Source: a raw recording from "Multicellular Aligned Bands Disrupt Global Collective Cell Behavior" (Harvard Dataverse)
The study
The authors confine primary pig aortic valve interstitial cells to circular collagen islands, nominally 400 µm across, microcontact-printed on soft (~20 kPa) polyacrylamide gels, and study their collective behavior. The cell type is inferred from the paper; the files are unlabelled.

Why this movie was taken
It is one of several islands imaged about daily with calcium depleted from 24 or 48 h after seeding; untreated islands belong to a separate experiment. Here 1 mM EDTA, which chelates calcium (needed for cadherin cell-cell adhesion), was present from 24 h to the end. Its addition is inferred to come just after frame 1, so only frame 1 is before treatment. Grey is 20x phase contrast, with no fluorescent marker; 0.70 µm per pixel, field 694 µm. There are four frames at one stage position: culture day 1 (0.0 h, about 24 h after seeding), day 2 (23.9 h), day 3 (47.1 h) and day 4 (70.8 h). Single cells cannot be followed between frames. Focus, optical contrast and position vary between visits; frames are binned 2x2, background-evened, set to one fixed contrast and not registered.

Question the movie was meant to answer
What happens, if anything, to the number, shape and arrangement of cells on an island over three days with calcium depleted from 24 h?

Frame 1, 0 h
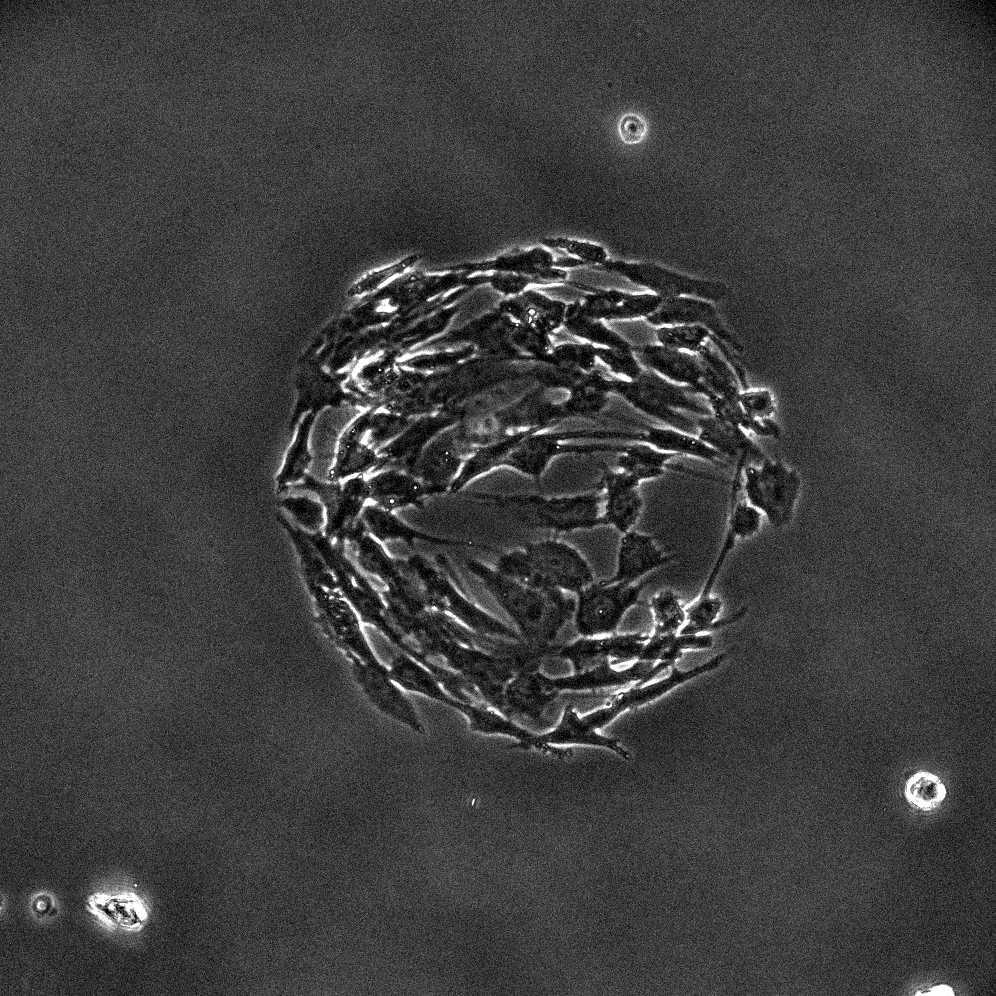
These valve interstitial cells, the fibroblast-like cells that maintain the aortic valve's matrix, have attached to a collagen disc and are still filling it a day after seeding. Integrins grip the collagen, and actomyosin pulls through those adhesions against the soft gel. In confined fibroblast-like cells generally, cadherin junctions can also pass tension from neighbour to neighbour, and an adhesive boundary tends to turn elongated cells parallel to it. EDTA will test how far the group depends on calcium-dependent cell-cell contact, although integrins also need divalent cations, so looser cell-matrix grip would be a competing explanation for any later change.

In this pre-treatment state the cells are well spread and mostly spindle-shaped, and many around the rim lie along its curve, so boundary guidance is probably already at work. The layer is incomplete: cells crowd and overlap in the upper and left parts, while bare gaps remain in the centre and toward the right, bordered by broader, polygonal cells and crossed by thin processes. One taut, slender process spans the open right margin, suggesting a cell under tension between distant anchors. The few cells off the island are mostly rounded, as expected where there is no collagen to spread on. Phase contrast shows cells touching but cannot show whether cadherin junctions have formed.

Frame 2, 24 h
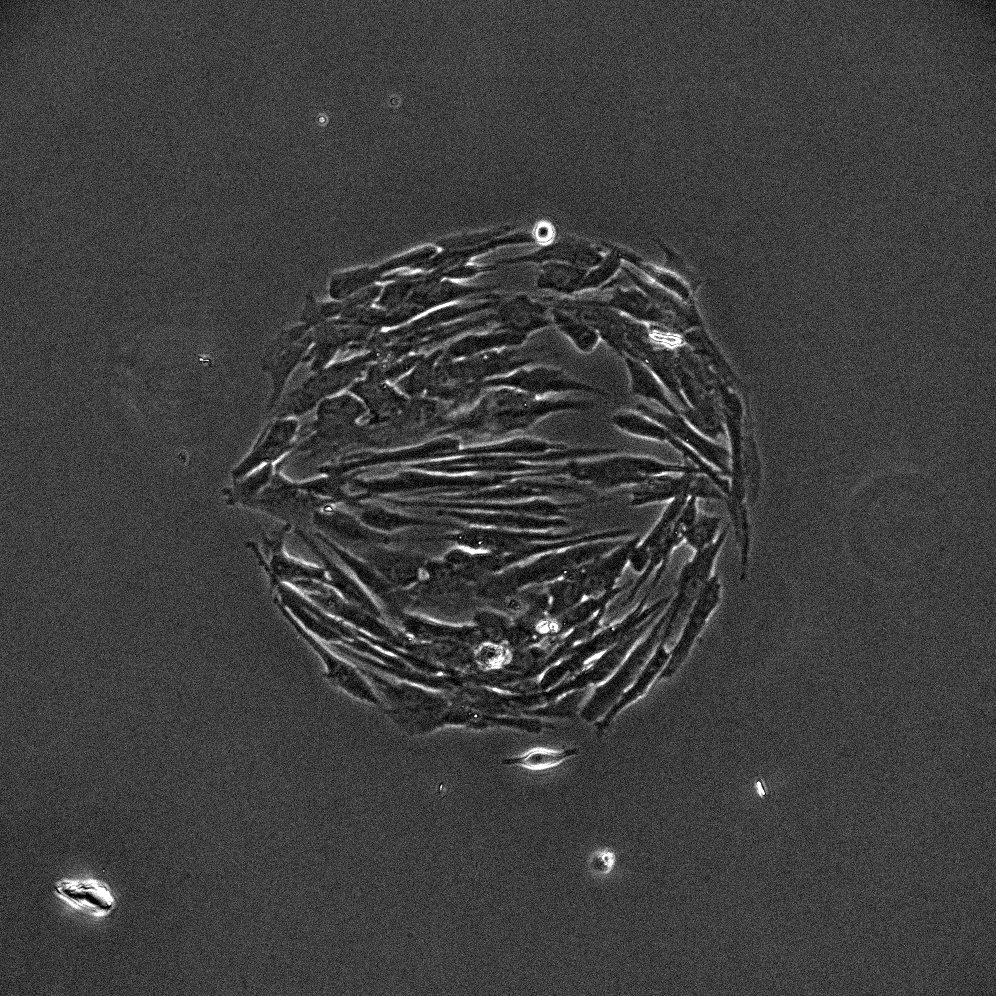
The cells have kept their grip and ordered themselves after a day in EDTA. Elongated cells now bridge much of the former central gap in near-parallel files, while rim cells follow the curve above and below. These orientations converge at opposite left and right edges, as in a confined nematic layer, where rod-like cells align with both neighbours and boundary. The ordering is regional: packed patches toward the upper left and low in the centre are still broad and polygonal, like cobbles. Crawling, elongation and division could each have filled the gap; daily frames cannot separate them.

The island is not shrinking, and nearly all its cells remain spread, with only a few compact, bright ones that could be dividing, dying or loosely attached. Widespread loss of integrin adhesion is therefore unlikely so far. EDTA binds calcium more tightly than magnesium, so enough magnesium probably remains for integrins, and calcium may be only partly depleted. In other fibroblasts on discs, chelating calcium with EGTA weakened cadherin contacts yet left single-cell traction unchanged and edge cells circumferential (PMC8478414), so contact guidance could act here without strong junctions, which are invisible in phase contrast. Two islands of this study not yet given EDTA also filled in over the same culture day, so the filling needs no calcium loss. Bare collagen persists, mainly toward the upper right.

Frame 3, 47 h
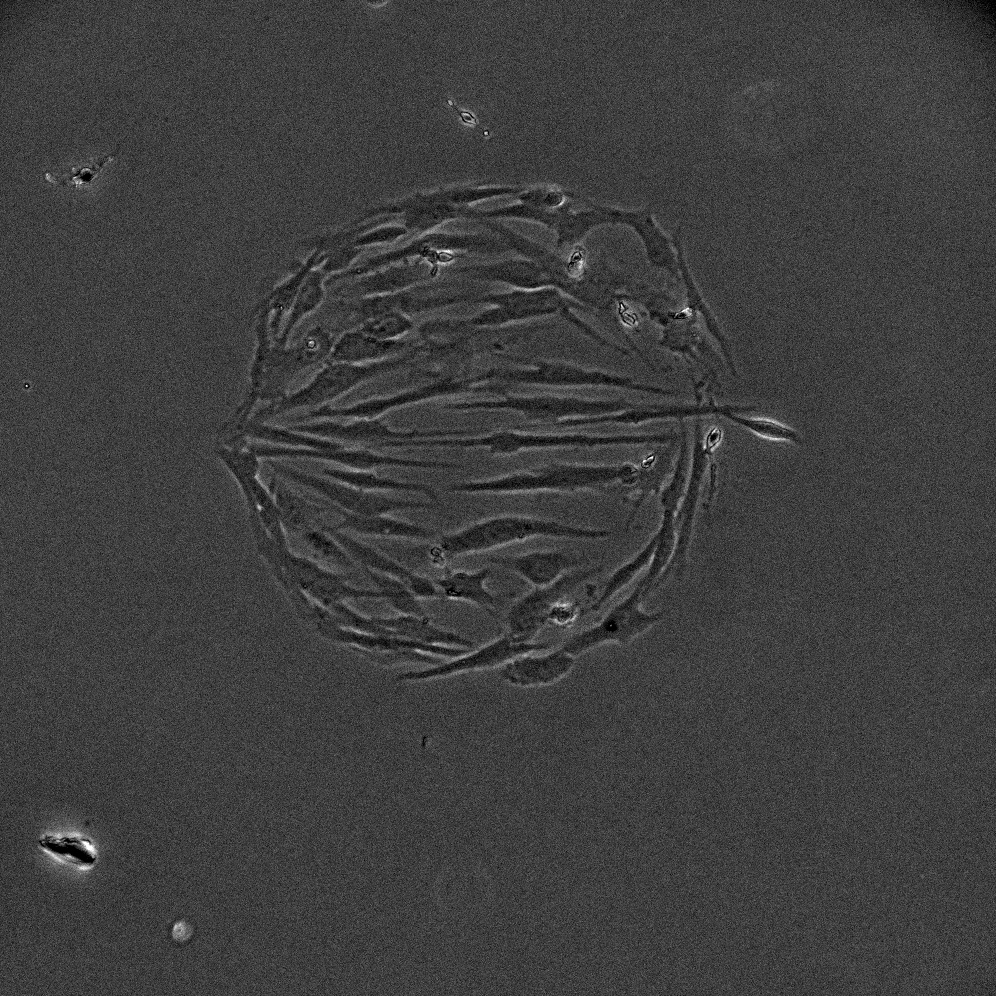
The group is now losing cells while those that remain line up more strictly. Only about 60 spread cells can be picked out, and bare collagen, a small share of the disc at 24 h, now opens over roughly a fifth of its interior. The weaker optical contrast could hide thin edges, but not account for gaps this wide: two other islands imaged with similarly weak contrast show almost none. The remaining cells are still long and spread, their central files still converge at opposite left and right edges, and the outline has barely contracted. So the cells have thinned out rather than been pulled into a clump.

Several small, shrivelled, refractile bodies lie among them, probably dying cells or remnants, so death and detachment probably outpace division. Prolonged calcium depletion could weaken cadherin contacts, integrin grip or survival signalling; washing at a medium change could also remove loose cells. The cobbled patch toward the upper left has given way to more elongated cells; its broad cells may have been lost or have stretched out. Central alignment is tighter than at 24 h despite wider spacing, so close packing is not needed to maintain it: contact guidance, cell polarity or remodelled collagen may hold it. At the right pole, one spindle cell extends about 60 µm past the rim cells.

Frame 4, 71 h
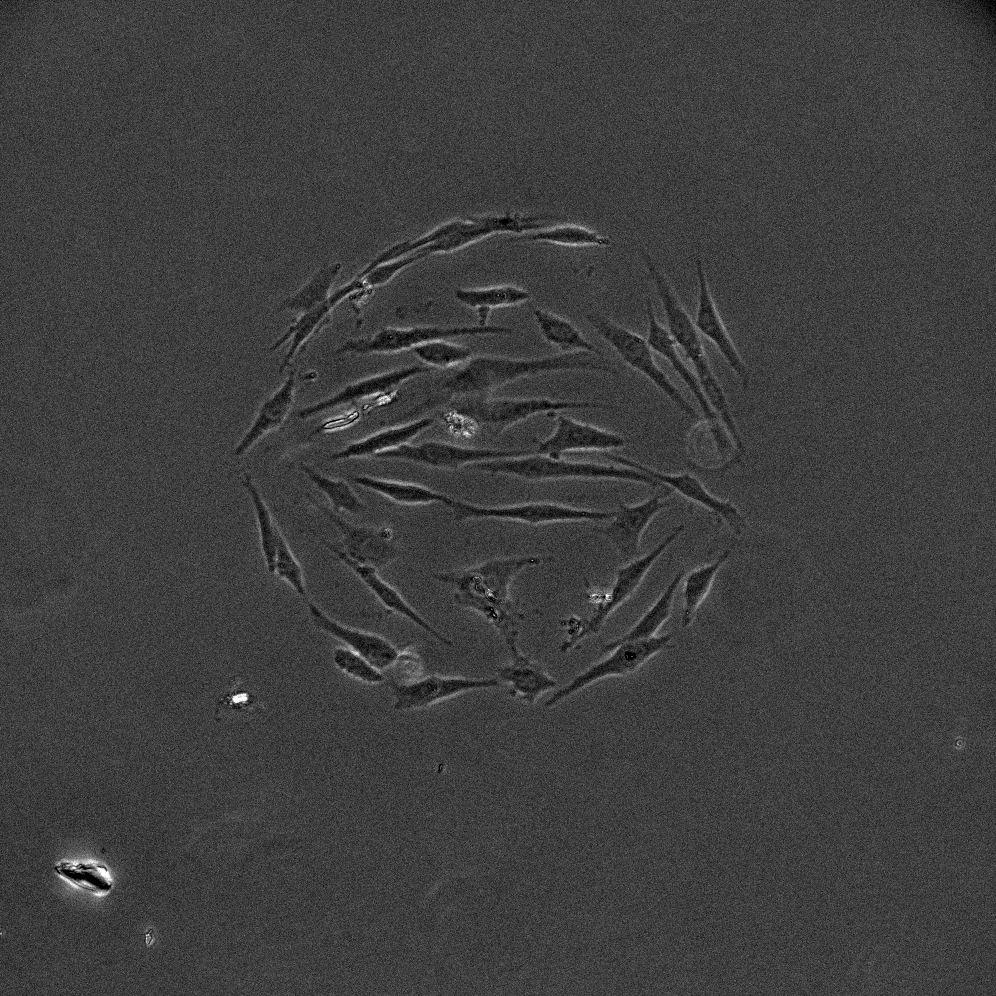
The island keeps losing cells, and the survivors now act more like separately anchored spindles than a layer. About 40 remain, most bordered by bare collagen, which covers nearly half of the disc's interior, and many central cells are shorter than the long files at 47 h. Outlines are crisp here, so the thinning is real. Granular, refractile remnants and a ragged cell low in the centre suggest continuing death, though detachment may contribute. The cell group still spans nearly the same disc, so the survivors keep their integrin grip, and presumably some tension, without clumping.

Their bipolar order has loosened only to about its 24 h level: rim cells follow the curve, central cells lie mostly along the same axis, and upper-right spindles slant toward the right pole. Rim guidance cannot directly orient isolated interior cells, so retained polarity or aligned matrix probably helps, although some tip-to-tip contacts remain. Over three days, the group filled in and ordered, then thinned. Three sister islands on the same schedule thinned too, whereas two islands given EDTA a day later stayed almost fully covered on this culture day. Ageing in culture alone is therefore an unlikely cause, and early or longer calcium depletion fits better. But those two were larger and apparently in another well, and weakened cadherin contact, reduced integrin grip and toxicity remain inseparable.

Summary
Valve interstitial cells grip the collagen disc through integrins and pull on it with actomyosin, while the disc's edge and neighbouring cells help set their direction. At 0 h, before EDTA, mostly spindle-shaped cells were crowded on part of the disc, with broad, polygonal cells beside central and right-hand gaps. By 24 h, they had filled most of the central gap and formed near-parallel files converging at opposite left and right poles, with curved files along the rim and patches of polygonal cells still packed toward the upper left and low in the centre. By 47 h, the layer had thinned to about 60 recognisable cells: long and spread, they were more strictly aligned, but bare collagen had opened over roughly a fifth of the disc's interior, and shrivelled, refractile bodies lay among them. By 71 h, about 40 cells remained, many shorter and isolated, with nearly half the interior bare; bipolar order had loosened to about its 24 h level. The group spanned nearly the same disc throughout (about 380 to 360 µm), so survivors kept their hold without pulling into a clump. Death and detachment probably outpaced division after 24 h, but daily frames cannot show the balance.

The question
The movie answers partly. It shows the changes clearly, but not their cause. Cell number did not visibly fall by 24 h, then dropped clearly at 47 h and again at 71 h. Shape shifted from mixed spindle and polygonal cells at 0 h, through slender files beside remaining polygonal patches at 24 h, to mostly long, slender cells at 47 h and somewhat shorter spindles at 71 h. Arrangement became bipolar by 24 h, sharpened during thinning at 47 h and loosened by 71 h. Other islands narrow the cause. Two not yet given EDTA also filled in over the first day, so filling does not need calcium loss. All three sister islands compared on this schedule thinned similarly, while those same two, given EDTA a day later, stayed nearly covered on the last day. Culture age alone is therefore unlikely, but even after a similar time in EDTA (about 47 h) the later-treated pair kept its cover, so timing, cell density or the well must matter too. Weakened cadherin contact, reduced integrin grip, toxicity and washing remain possible; without never-treated islands or a junction marker, they cannot be separated.

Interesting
1. The left-right axis is already hinted at by converging cells at 0 h and stays within a few degrees through 71 h. Sister islands keep axes of their own, pointing in different directions, which argues against a cue shared across the dish. The cells may inherit an early direction, perhaps stored in polarity or aligned collagen. Persistence is fairly certain, the mechanism is not. Image collagen fibres, or remove the cells and reseed the island.

2. Cells beside gaps were often broad at 0 h, yet at 71 h most survivors stayed slender despite ample bare collagen. Low divalent ions may limit lamellipodial spreading, or cells may have become more polarised. However, long, slender cells also border bare collagen in an untreated island on culture day 1, so slenderness does not require EDTA. The shape difference is fairly clear, its cause a guess. Restore calcium, and stain actin and focal adhesions.

3. At 47 h, a spindle extends beyond the right pole, where files converge; none is evident there at 71 h. Converging forces might push cells out at such defects, but at 24 h another spindle lay just outside the lower rim, far from either pole, so chance migration or stray attachment is at least as likely. Confidence is low. Frequent imaging and traction-force mapping across many islands would test it.

